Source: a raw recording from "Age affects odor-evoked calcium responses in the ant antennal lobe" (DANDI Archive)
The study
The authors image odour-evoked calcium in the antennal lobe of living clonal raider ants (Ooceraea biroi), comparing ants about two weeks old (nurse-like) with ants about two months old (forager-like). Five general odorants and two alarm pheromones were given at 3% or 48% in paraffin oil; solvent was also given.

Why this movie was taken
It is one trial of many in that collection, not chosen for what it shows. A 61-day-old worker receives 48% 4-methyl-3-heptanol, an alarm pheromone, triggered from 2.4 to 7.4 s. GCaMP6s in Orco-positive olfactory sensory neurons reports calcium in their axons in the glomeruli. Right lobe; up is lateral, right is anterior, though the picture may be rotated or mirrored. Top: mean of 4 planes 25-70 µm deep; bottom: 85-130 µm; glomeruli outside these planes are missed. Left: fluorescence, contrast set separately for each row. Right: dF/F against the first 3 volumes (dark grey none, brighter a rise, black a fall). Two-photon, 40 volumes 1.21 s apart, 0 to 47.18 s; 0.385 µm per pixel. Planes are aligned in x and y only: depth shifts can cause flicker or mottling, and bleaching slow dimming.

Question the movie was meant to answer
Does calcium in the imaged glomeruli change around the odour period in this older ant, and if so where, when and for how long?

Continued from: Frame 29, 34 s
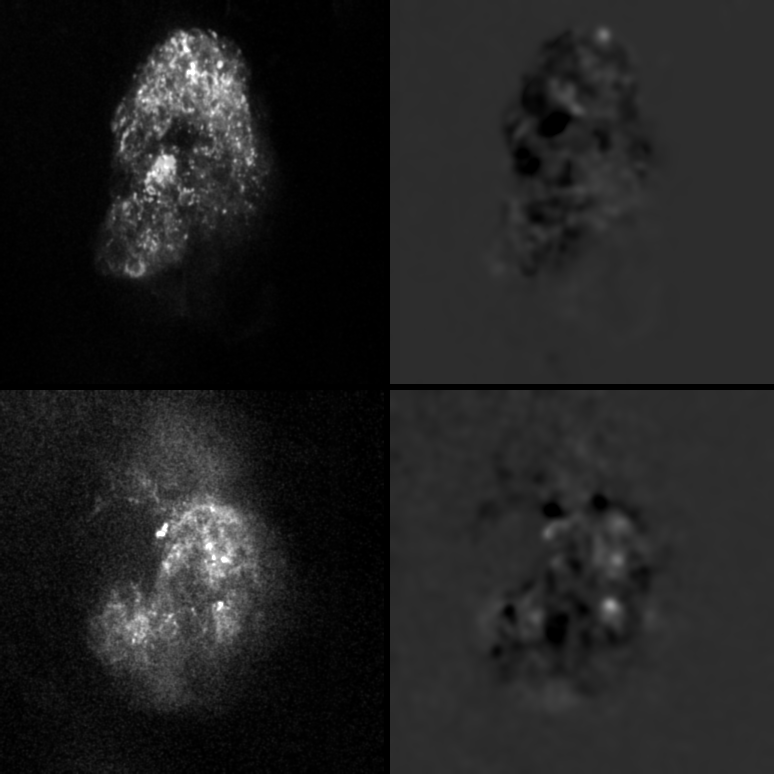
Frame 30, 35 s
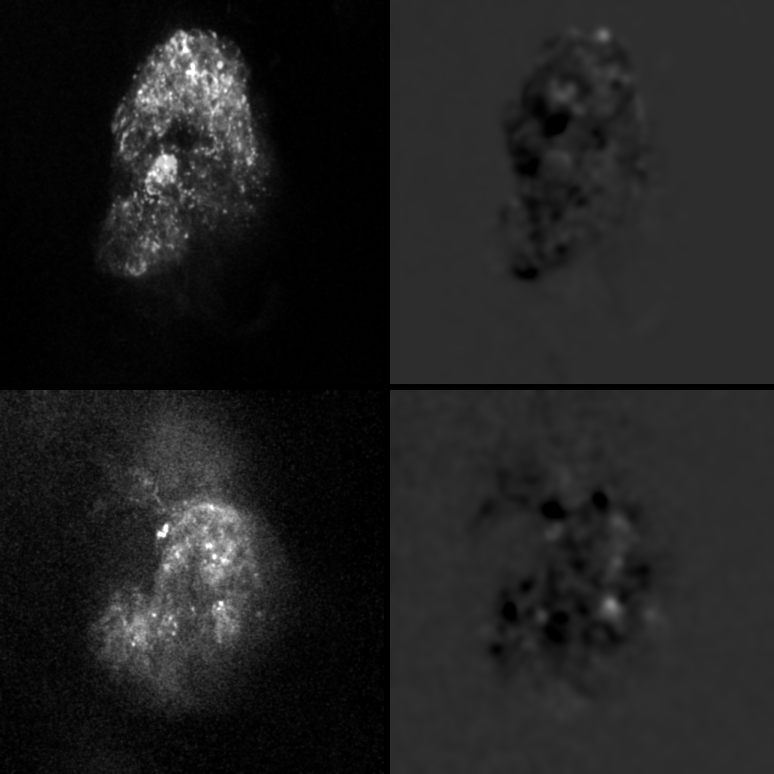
The brain has probably shifted a little further rather than swinging fully back, and no new glomerulus responds. Deep rises shrink together at 35 s: the branched one lateral to the anterior glomerulus, the one at the border of the axon-poor area and the posterior-medial one, while neighbouring falls spread. In the shallow planes, a ring of labelled terminals at the medial end of the lobe dims into a sharp fall, although the lateral tip keeps its rise. Presynaptic inhibition could reduce calcium in several glomeruli, but such scattered losses nearly 28 s after the trigger fit a change in sampled depth better.

The deep anterior glomerulus stays raised, most strongly around its lateral punctum, but its rise is slightly weaker and more compact. Because its neighbours weaken in the same volume, this is not clean evidence of calcium clearance. Its signal does outlast theirs, so a lasting depth offset and prolonged firing both remain possible.

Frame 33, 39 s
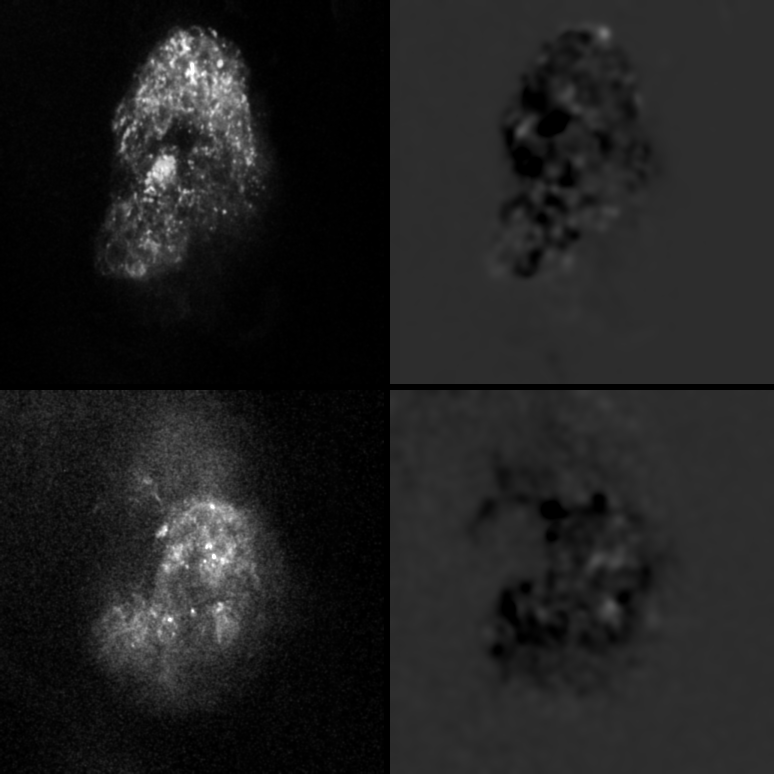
The brain has probably shifted depth again between 38 and 39 s, and the deep anterior glomerulus loses part of its signal with that shift rather than through a clean calcium decay. Its compact rise holds at 36 and 38 s, then becomes weaker and patchier within one volume, nearly 32 s after the trigger ended. Its lateral punctum dims in the same volume, as does the intense punctum beside the axon-poor area, while posterior-medial falls merge. The drop resembles that at 29 s, and bleaching would be more gradual.

The shallow terminals change at the same moment: falls spread through the middle of the lobe and toward its medial end, and the bright glomerulus again looks looser and more granular. Broad presynaptic inhibition could lower terminal calcium, but would not readily alter that texture. Some of the deep rise survives, so a lasting depth offset still competes with prolonged firing. No new glomerulus responds convincingly.

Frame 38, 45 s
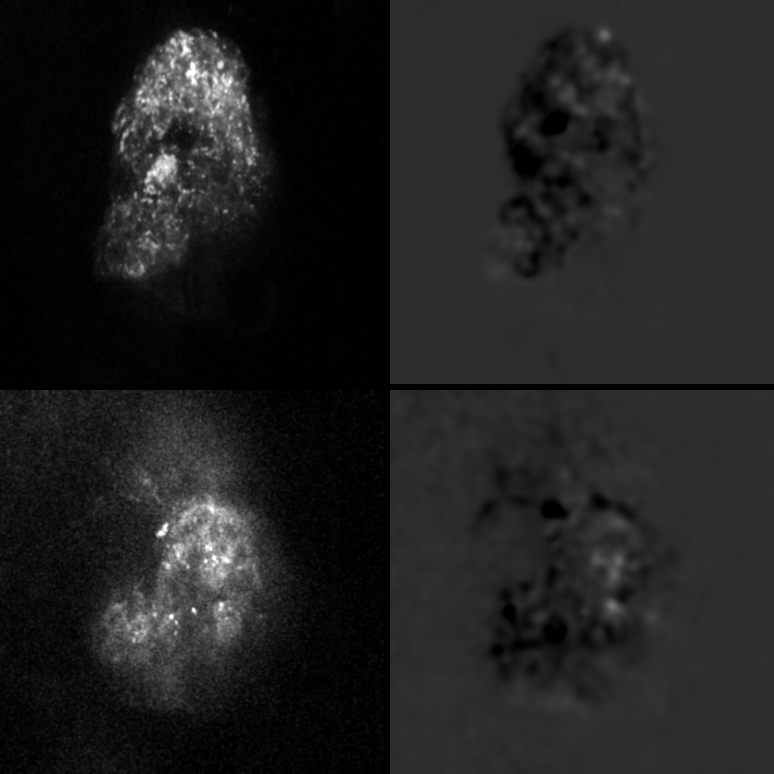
The deep anterior glomerulus now carries a weaker rise almost 38 s after the trigger ended. Its compact signal, patchy at 39 s, recovers to under 40% at 40 s, falls by nearly half at 41 s and returns to about 35% at 42-44 s before easing to about 30% at 45 s. Even these best values lie well below the 50-60% it usually held between 16 and 24 s, a slow decline that could be calcium clearance or drift in depth. Tissue lateral to it also brightens, becoming a broad, branched rise by 42-45 s that is about as strong but has no clear glomerular outline. Renewed firing could raise GCaMP6s there, but nothing ties such a late increase to the pheromone. The intense punctum beside the axon-poor area has also recovered from its fall at 39 s, so a change in sampled depth is more likely.

The posterior-medial falls ease at 40 s, return at 41 s, then ease again, leaving a compact dark spot. Shallow medial falls also come and go. Local presynaptic inhibition could produce such a spot, but shifting puncta could as well. With recording nearly over, the anterior glomerulus remains a candidate, not a demonstrated response.

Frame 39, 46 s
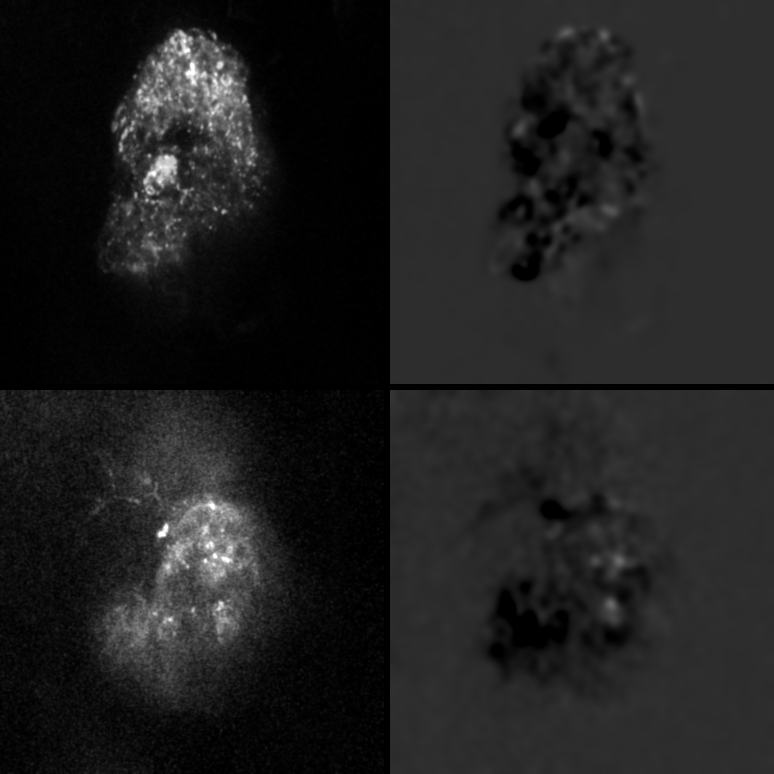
The brain has probably shifted depth once more, and the deep anterior glomerulus keeps only a weak rise, almost 39 s after the trigger ended. In the posterior-medial deep lobe, scattered falls merge into one broad fall as the labelled terminals lose their granular texture and blur. Meanwhile the fine process beside the axon-poor area comes back into view as a branched network. Strong presynaptic inhibition could lower calcium in those terminals, but would not reveal these branches. The compact dark spot at 45 s is therefore better explained by motion as well.

The branched rise lateral to the anterior glomerulus becomes less extensive, while the glomerulus's own rise stays compact but slips to just over 20%, less than half of its level at 16-24 s. In the shallow planes, medial falls deepen as the bright glomerulus becomes more sharply outlined. The anterior glomerulus has thus faded slowly, with dips, over more than 20 s. Lingering odour followed by calcium clearance could do that, but so could a lasting depth offset that drifts, so this trial shows no secure pheromone response; a weak one could be hidden by motion.

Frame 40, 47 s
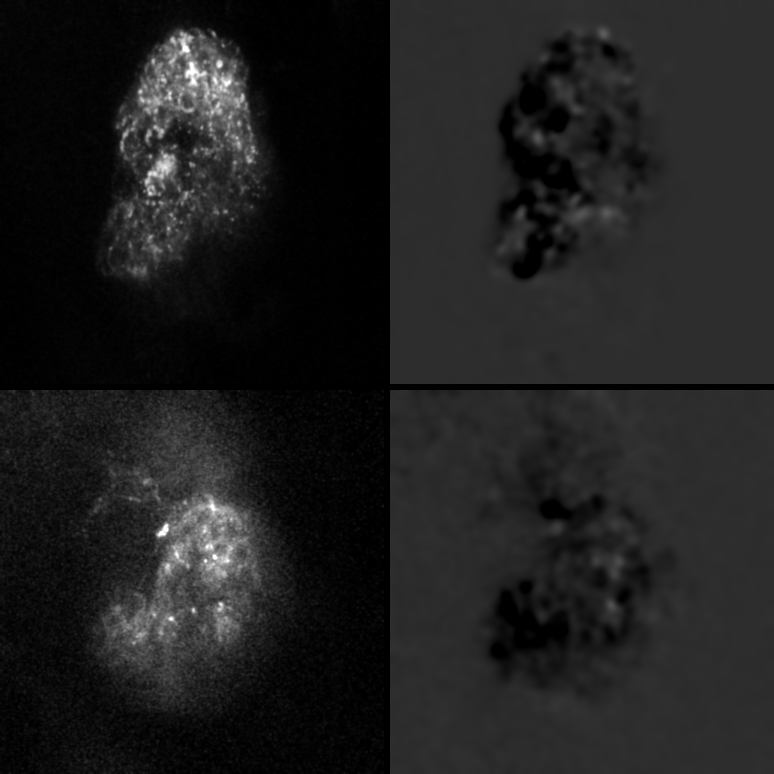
The brain has probably shifted depth again as the recording ends, and no glomerulus starts a convincing calcium response. In the shallow planes, falls spread along the posterior edge and join around the bright glomerulus, whose terminals turn loose and granular again. Ring-like groups of terminals appear beside the dark central area, and presynaptic inhibition could lower calcium but would not bring new rings into view.

The deep anterior glomerulus loses about half of its remaining rise within one volume, almost 40 s after the trigger ended, and ends only about 12% above baseline. Its lateral neighbour weakens too and the branched process changes shape, so this last step is not clean calcium clearance. The posterior-medial fall persists although some granular texture returns there.

Over the whole trial, that glomerulus is the strongest sustained candidate: it rose from 7 s, held near 55% from 16 to 24 s except for one dip, and then declined, faster than the tissue around it. That time course could be a late, slowly clearing response. But the rise stayed at one end of the glomerulus, and its sharp dips mostly came with motion, so a drifting depth offset remains a serious alternative. This trial cannot show that the older ant lacks a response, since motion or unsampled depths could hide one.

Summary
Orco-positive sensory neurons carry odour information from the antenna to the antennal lobe, where terminals of similarly tuned neurons share a glomerulus. Spikes open calcium channels there, and GCaMP6s reports the entry. The first three volumes, all before odour could act, define the baseline, so their flat dF/F is partly built in. From about 4 s, just after the trigger, the brain probably began shifting in depth, turning neighbouring tissue into paired rises and falls. One deep anterior glomerulus brightened at its lateral end from 7 s, to nearly 40% by 10 s and then, in a second step, to 50-60% from 16 to 24 s, with one dip at 19 s. This rise, about 6 µm across, left most of the glomerulus's ring unchanged. It then declined, to about 35% at 42-44 s and 12% at the end, with sharp dips at 29, 39 and 41 s. The shallow lobe resembled itself at 22-23 and 33 s, swung furthest at 30 s, and returned toward another depth at 24, 31 and 34 s. Two smaller shallow spots also stayed raised: one in the lateral half from 8 to about 33 s, against a dark fall, and one at the lateral tip from about 25 s. Neither took on a convincing glomerular shape.

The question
The movie answers this only partly. It shows no large, widespread calcium rise during the odour, and one main candidate: the deep anterior glomerulus, raised from 7 s to the end, strongest at 16-24 s. The 0 and 16 s frames show its change; 30, 35 and 47 s show its later decline. Slow timing does not exclude calcium. When the same ant smelled 48% 3-hexanone, whole deep glomeruli filled within 1-2 volumes of the trigger, passed 100%, and many were still raised at 47 s. That makes the absence of any such broad response here meaningful, but the candidate starts later and is far smaller. A second trial of the same pheromone in this ant also shows a compact, long-lasting rise in the anterior deep lobe, from about 5 s; whether it is the same glomerulus is unsure, and that recording moves even more. The repeat favours a real response; the confinement to one end and the dips shared with nearby tissue favour depth drift. Falls are insecure evidence of inhibition. A weak, brief or unsampled response remains possible, and one trial cannot reveal an age effect.

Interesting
1. Several glomeruli look like rings of labelled terminals around a dimmer core. In the deep anterior one the core brightens by about a quarter at 12-16 s and returns to baseline by 34 s, while the ring hardly brightens. Axons may end mainly in an outer shell, as described in honeybees; a section off-centre would then look filled, mimicking a response. Moderately sure. Test with a structural stain and dense depth stacks.

2. The shallow lobe seems to revisit similar depths, while the deep planes mostly drift away from their starting view. Haemolymph pumping or muscle activity could move the brain, perhaps with pheromone-evoked arousal. Confident of movement, unsure of its cause or link to odour. Compare solvent and pheromone trials with faster volumes, a calcium-insensitive marker and muscle recordings.

3. A fine, branched process borders the deep axon-poor area, clearest from 0 to 8 s, faint through most of 29-45 s and partly back at 46-47 s. It could be stray Orco axons or an autofluorescent trachea; its changes are probably depth-related. Identity uncertain. Test with Orco and tracheal staining, and imaging in unlabelled ants.

